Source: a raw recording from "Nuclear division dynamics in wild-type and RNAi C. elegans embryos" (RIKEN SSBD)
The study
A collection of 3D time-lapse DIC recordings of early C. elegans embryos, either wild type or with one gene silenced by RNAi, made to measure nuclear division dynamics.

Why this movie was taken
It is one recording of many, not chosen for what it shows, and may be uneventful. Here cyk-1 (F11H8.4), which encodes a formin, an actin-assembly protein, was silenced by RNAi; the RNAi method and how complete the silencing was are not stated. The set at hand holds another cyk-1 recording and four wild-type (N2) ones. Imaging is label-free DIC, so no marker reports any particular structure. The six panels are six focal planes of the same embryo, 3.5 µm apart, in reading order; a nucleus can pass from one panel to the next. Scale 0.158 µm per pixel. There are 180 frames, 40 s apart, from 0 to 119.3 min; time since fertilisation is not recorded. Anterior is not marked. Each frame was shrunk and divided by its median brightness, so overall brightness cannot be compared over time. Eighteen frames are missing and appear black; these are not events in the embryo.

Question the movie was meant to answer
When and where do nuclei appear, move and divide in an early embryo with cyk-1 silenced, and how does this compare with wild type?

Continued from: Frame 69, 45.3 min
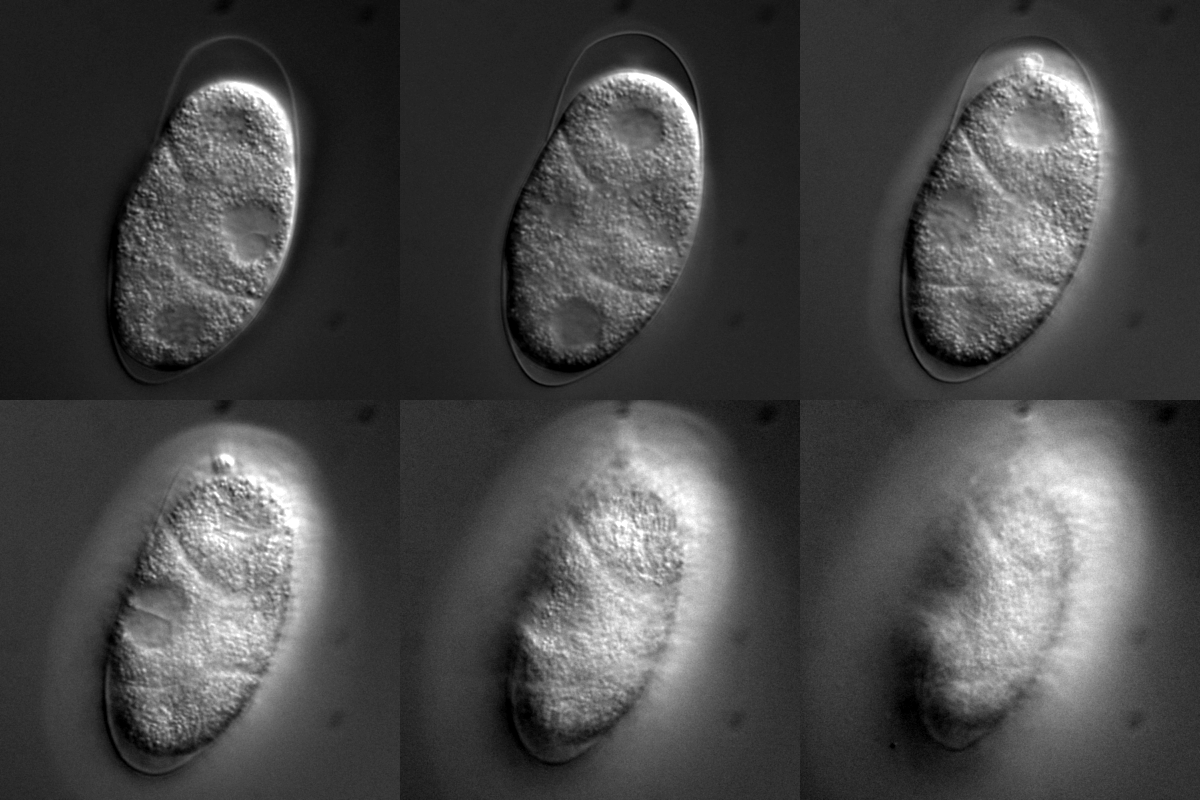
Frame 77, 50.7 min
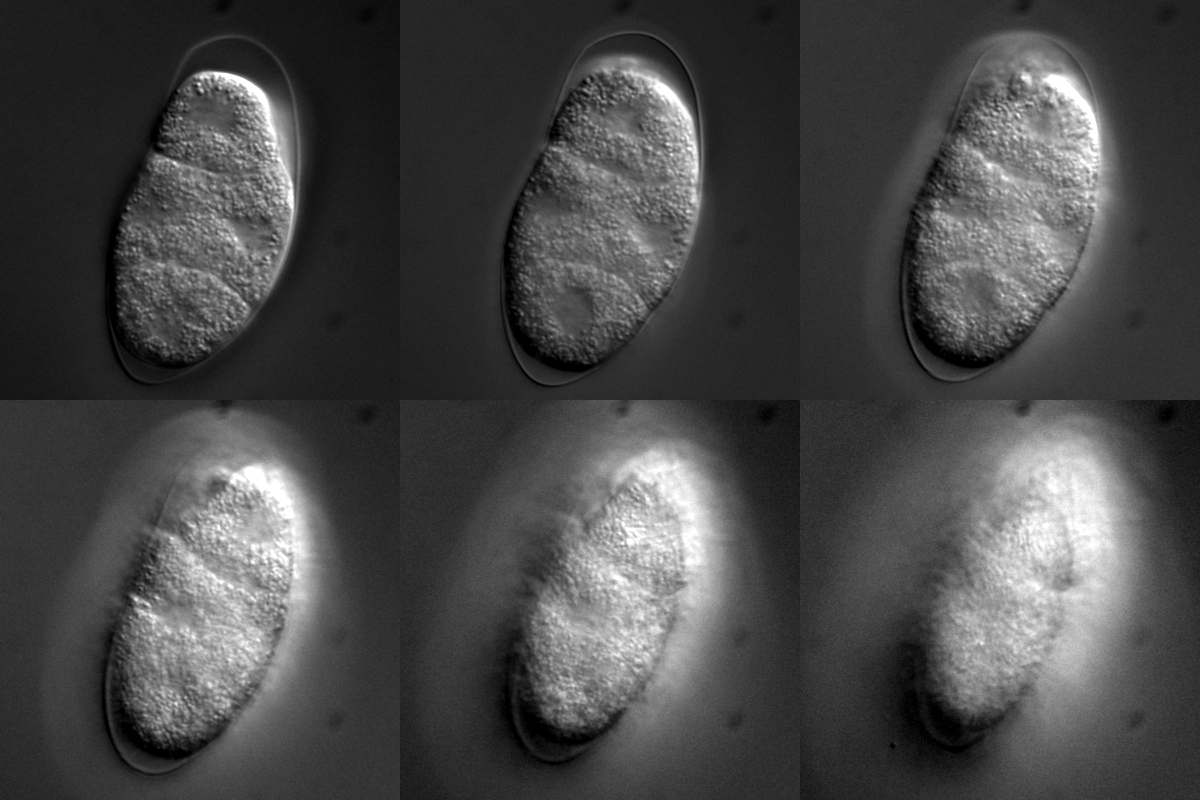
The embryo enters a third mitosis, about 15 min after the second, but its nuclei no longer act in unison. The paired mid-embryo nucleus in the deeper planes loses its outline first, by 47.3 min. The anterior nucleus and the other mid-embryo nucleus fade through 48 to 48.7 min, the latter keeping its septum almost until breakdown. The posterior one stays sharp until 48.7 min and is an irregular clearing by 50.7 min. Envelope breakdown thus spreads over some two to three minutes, whereas the earlier pair broke down together, suggesting that mitotic regulators now mix less freely. Wild-type posterior cells also lag, so retained polarity could contribute.

The anterior boundary spans the embryo in several planes by 48 to 48.7 min, and by 50.7 min the posterior one arches forward around a rounded lobe. The two compartments outlined at 40.7 min have thus been remodelled into anterior, middle and posterior ones, the middle holding both paired nuclei. Complete sealing remains unproven.

At 50.7 min the anterior flank has drawn inward, probably from mitotic rounding or renewed furrowing, so the cyk-1-silenced cortex still contracts.

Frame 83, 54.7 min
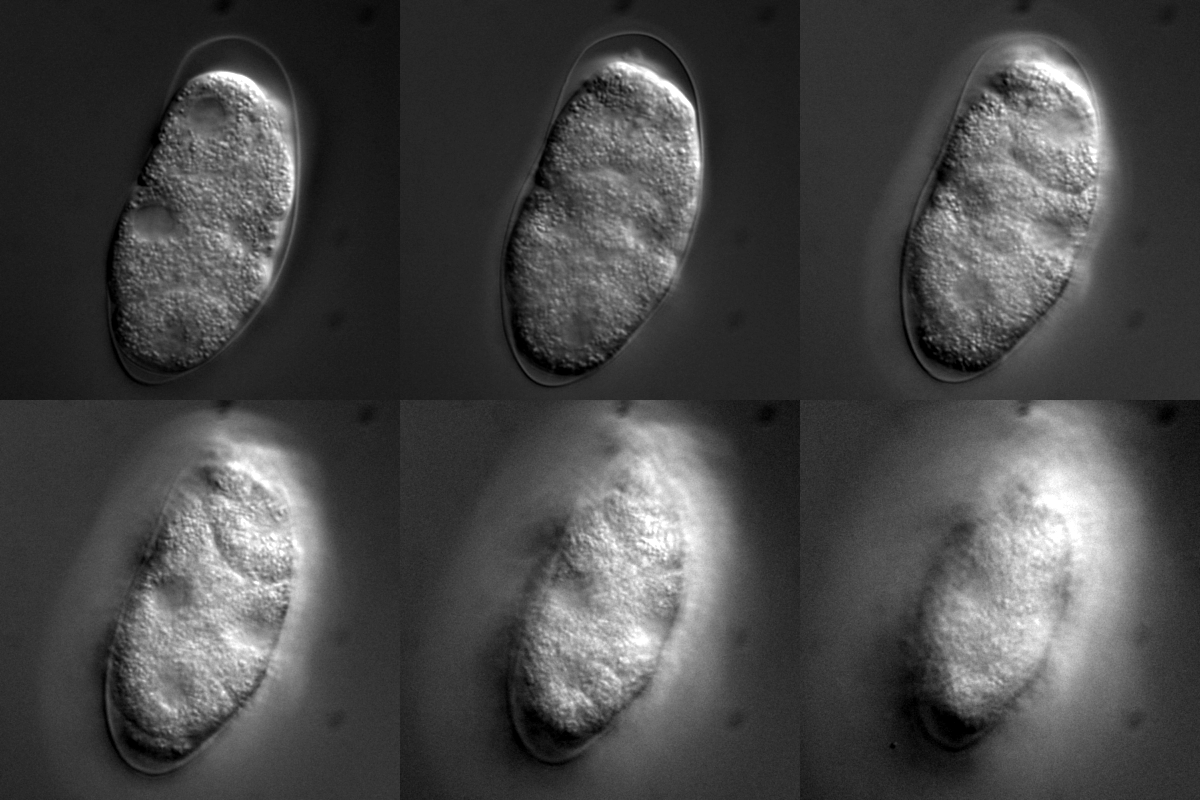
The embryo is completing its third mitosis region by region, and nuclei return first in the anterior and middle compartments. The posterior compartment still shows an elongated granule-poor tract along its axis at 52 min, probably its spindle. By 54.7 min smooth discs are distinct in the anterior and at the mid-embryo flank, while clearings in the posterior remain blurred, so the posterior lag seen at envelope breakdown persists. At least six nuclei or clearings are now spread across the planes. This fits division at all four nuclear sites, but the total cannot be counted confidently, particularly since the two mid-embryo sites held paired discs.

Cortical contraction peaks early: the anterior flank indentation relaxes by about 54 min, and both boundaries fade in the shallowest plane. The anterior boundary persists in deeper planes, where a new curved edge outlines a lobe within the anterior compartment by 54 to 54.7 min. This is probably a furrow between newly separated nuclei. In the posterior, a faint arc nearer the tip takes the place of the old boundary by 54.7 min. With cyk-1 silenced, the embryo thus keeps making membrane partitions, but whether they seal remains uncertain.

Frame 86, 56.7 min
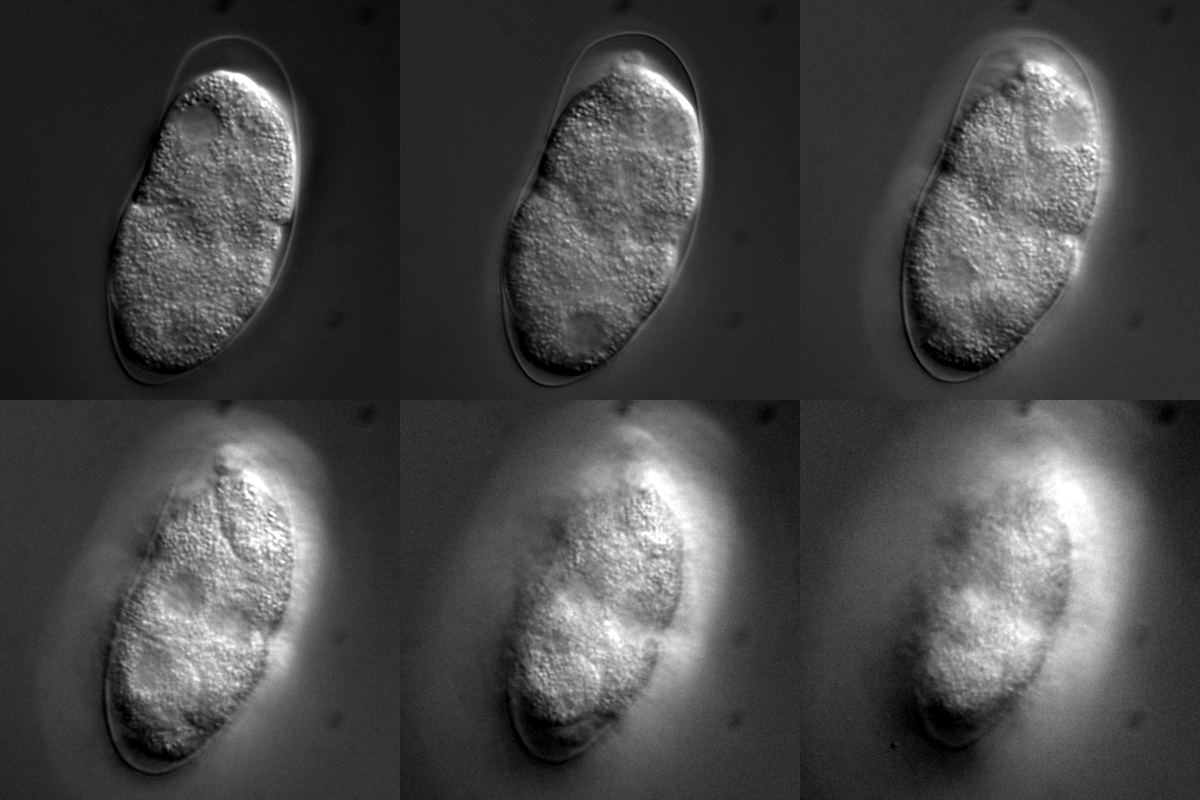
The posterior compartment finishes the third mitosis with two nuclei while the embryo's internal partitions are again rearranged. By 56 to 56.7 min one smooth disc sits at the tip and another lies further forward and deeper along one flank, as expected after a spindle along the posterior axis; both were blurred clearings at 54.7 min. A shallow arc now lies just ahead of the tip nucleus, several micrometres nearer the tip than the boundary of 53 min. It may be a new furrow between these probable sisters, or the old membrane shifted or tilted. Another nucleus sharpens near the anterior flank opposite the shallow anterior one, probably as its envelope re-forms and imports protein. The mid-flank nucleus dims at 55.3 min and leaves the shallowest plane by 56 min, probably moving deeper rather than re-entering mitosis so soon.

The transverse anterior boundary fades between 54.7 and 56 min, and the rounded anterior lobe loses its posterior edge. Its long edge persists, straightens and reaches the anterior tip, separating the two anterior nuclei at least locally. Opposed notches meanwhile sharpen at mid-embryo. The three-compartment layout has therefore not lasted. With cyk-1 silenced, the cortex probably still ingresses, but several partitions seem to have been incomplete, although tilting membranes could also lose contrast.

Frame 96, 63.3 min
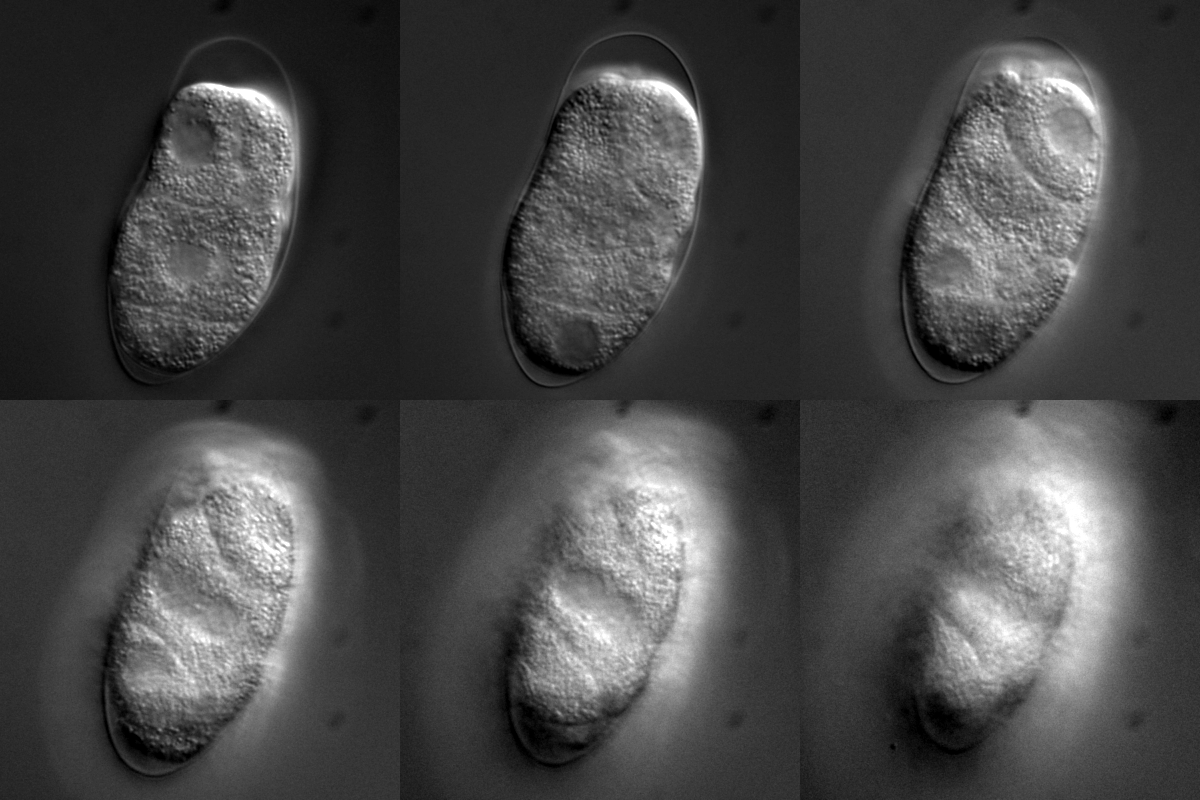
The embryo is between mitoses: its nuclei grow while the cortex relaxes and partitions become clearer. The opposed mid-embryo notches shrink from about 60 min and are nearly gone by 63.3 min, but boundaries remain as the outline smooths. In the shallowest plane a sharp posterior boundary is distinct by 58 min and persists, about 6 µm nearer the tip than the one seen at 53 min. It lies between the tip nucleus and its probable sister, so it may be that division's own furrow rather than the old membrane restored. Another boundary crosses near the former notches by 60 min.

Around the deeper anterior nucleus, a curved edge reappears by 58.7 min and becomes sharply rounded by 63.3 min, probably enclosing a cell-like compartment. Some late cleavage thus seems to hold with cyk-1 silenced, perhaps through residual formin, but sealing is still unproven.

At least six nuclei are likely across the planes. A mid-embryo one enters the shallowest plane by 62 to 63.3 min, probably by moving. No clear envelope breakdown has occurred about 16 min after the third round began, so this cycle may be lengthening slightly.

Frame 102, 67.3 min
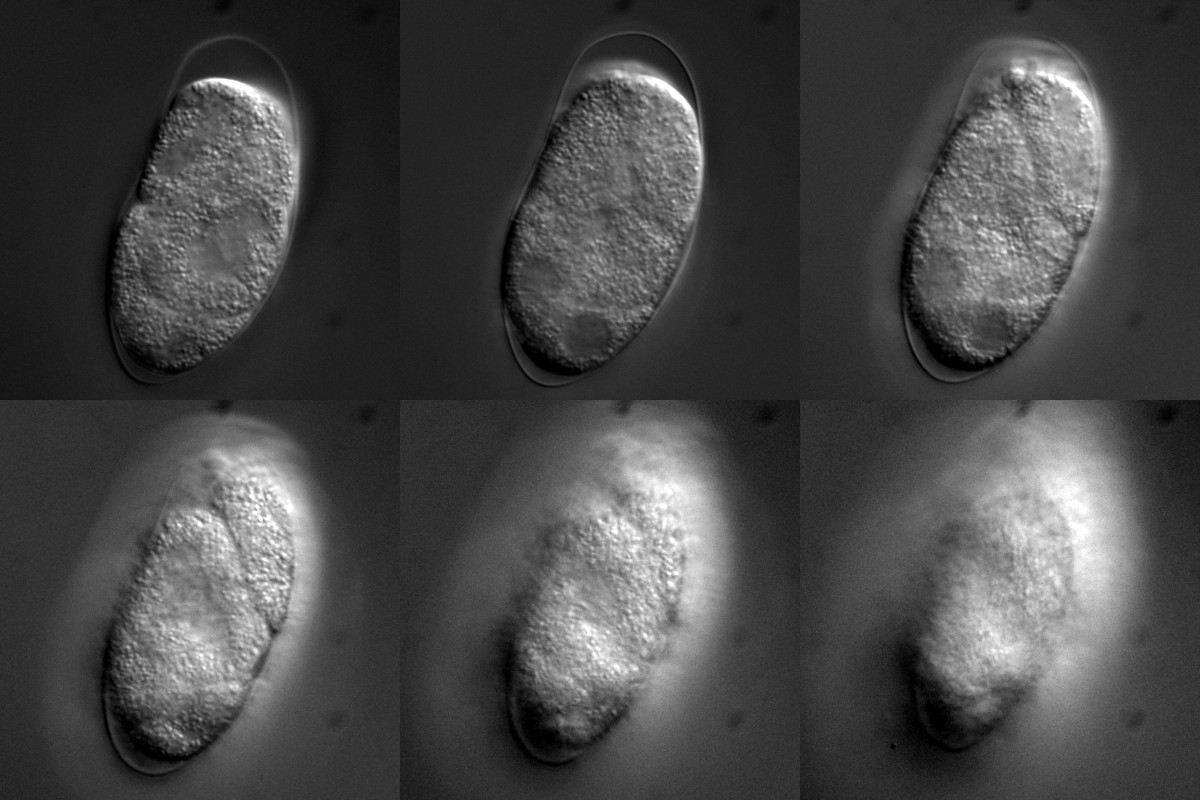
The embryo enters a fourth mitosis region by region, and the posterior lags again. The deeper anterior nucleus blurs by about 64.6 to 65.3 min and is gone by 66 min; the shallow anterior one fades between 65.3 and 66.6 min. The mid-embryo nucleus in the shallowest plane becomes a broad, irregular clearing nearer one flank by 67.3 min, as expected if its envelope has broken down and a spindle is forming. The two posterior nuclei, probably sisters, both remain: the tip one is a sharp disc and the one along the posterior flank is fainter. Entry comes about 18 min after the third, so the cycle lengthens modestly; wild-type posterior lineages also cycle more slowly, so some polarity may survive.

The rounded anterior compartment stretches along its flank, and its edge becomes a long, straight boundary from the anterior tip to a mid-embryo notch. Mitotic shape change or cortical contraction probably drives this, and its persistence supports a real partition. The boundary ahead of the posterior tip also holds through this interval in several planes. A notch sharpens on the opposite flank, so contractility returns with mitosis despite cyk-1 silencing.

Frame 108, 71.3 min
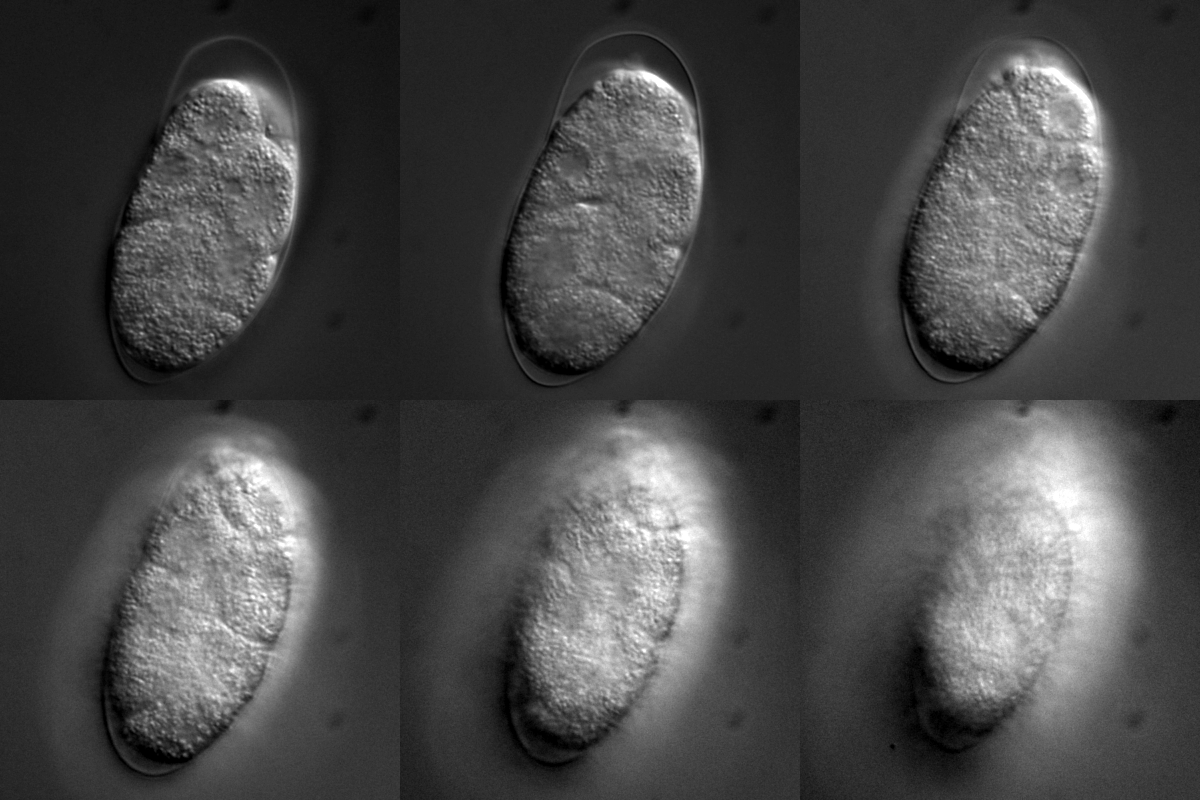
The embryo leaves its fourth mitosis at the anterior while its posterior is only entering it. The posterior tip nucleus stays sharp to 68.6 min, blurs at 69.3 and is gone by 70 min, probably through envelope breakdown, roughly 4 min after the first anterior nuclei; its neighbour along the posterior flank fades at about the same time. By 71.3 min smooth discs have returned along the anterior flank, so nuclear re-formation there overlaps mitosis in the posterior. The regions now seem to keep partly separate cell-cycle time.

A furrow cuts in near the anterior tip from 68.6 min and rounds off a lobe. By 70.7 to 71.3 min a transverse boundary runs between two flank discs, probably new sister nuclei, as expected of cleavage between spindle poles. The long inner edge of this flank compartment does not vanish. It bends inward at the new furrow, and by 70.7 to 71.3 min it outlines two rounded lobes with one disc each, the most cell-like division so far. A short transverse slit also opens within the middle of the embryo. The posterior boundary persists and arches forward around the posterior lobe, probably as that lobe rounds up in mitosis. The cyk-1-silenced cortex thus cleaves locally, but sealing is unproven.

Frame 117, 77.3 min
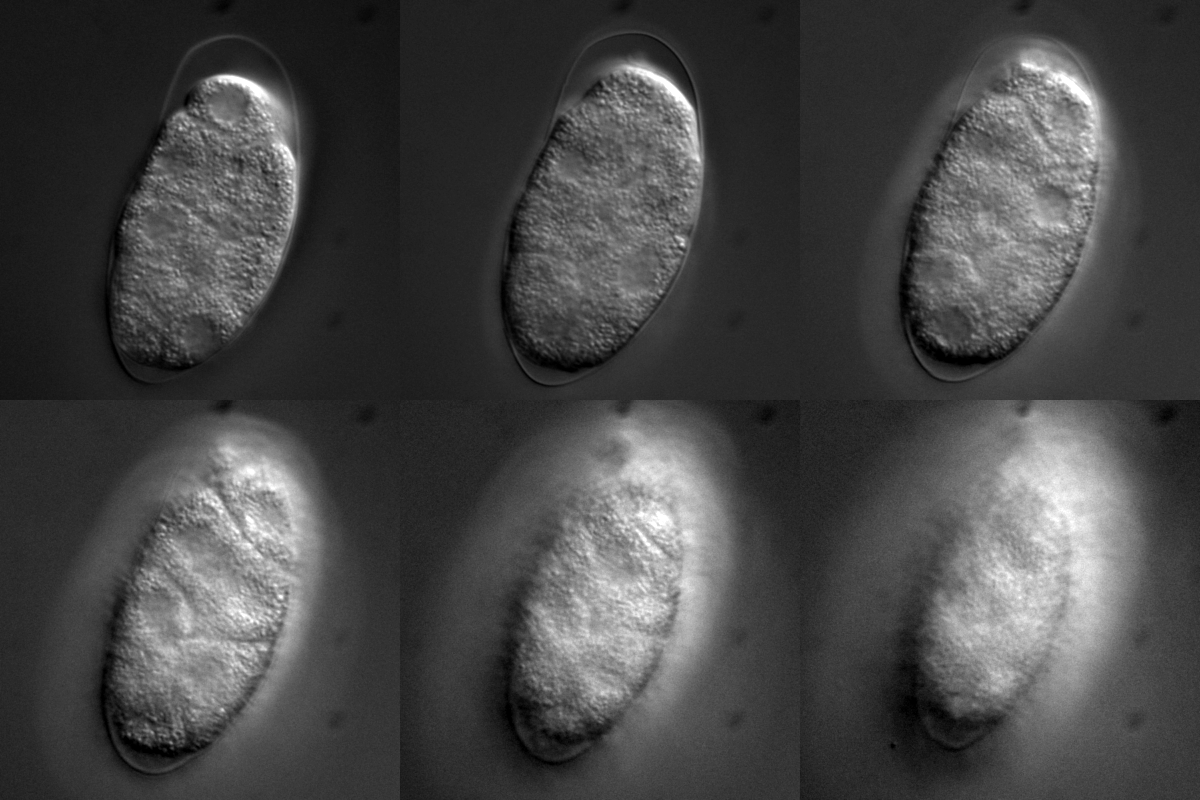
The posterior now completes its fourth mitosis, so nuclei are interphase-like from end to end. The posterior furrows around 73 to 76 min: a cleft nicks its tip and short edges run inward along the axis in the middle planes, as expected if a transverse spindle is directing cleavage. By 76 to 77.3 min smooth discs return there, some 6 to 7 min after envelope breakdown, and the tip rounds out again. No continuous membrane is clear between the probable sisters, so that furrow may have relaxed or tilted out of view.

The anterior-tip nucleus meanwhile sharpens and enlarges, probably by import, and the two flank sisters move apart. An oblique cleft from the anterior tip deepens beside the flank compartment by 75.3 min and persists, whereas the arched posterior boundary fades in shallow planes. At least seven discs are now likely. With cyk-1 silenced, nuclear multiplication therefore continues while partitions keep being remodelled, and sealing remains unproven.

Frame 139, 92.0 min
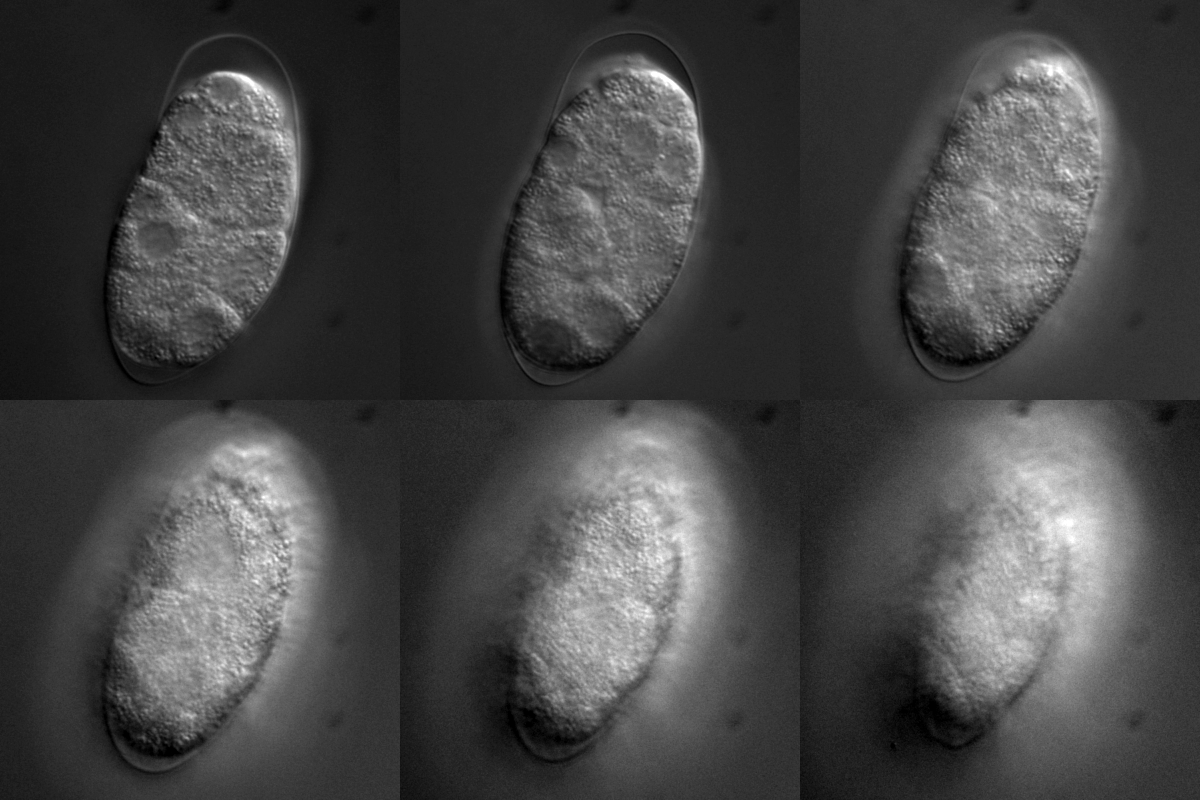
The embryo probably runs a fifth round of mitosis in its anterior while mid-flank and posterior nuclei wait. Most nuclei are still smooth discs at 80 min. The anterior-tip nucleus fades at about 84 to 85 min, and a large anterior-flank nucleus in the next plane is lost between 85.3 and 87 min, some 19 to 20 min after the first fourth-round breakdown. Broad clearings occupy deeper anterior and middle planes by 88 to 90 min, as expected of spindles. By 92 min several smaller discs lie in the anterior, two of them near the tip, so envelopes are probably re-forming there. The mid-flank disc stays intact throughout, as do two large posterior ones, so these nuclei lag well behind the anterior and the posterior delay is growing.

The oblique anterior cleft is gone by 87.3 min, so it was less durable than I suggested. In the shallow posterior, however, edges form a branching network by 80 to 85 min: one runs lengthwise from the tip between the posterior nuclei and others curve around the mid-embryo ones, and transverse boundaries cross the middle by 87.3 min. With cyk-1 silenced, cortex still partitions individual nuclei here, at least locally, although sealing is unproven.

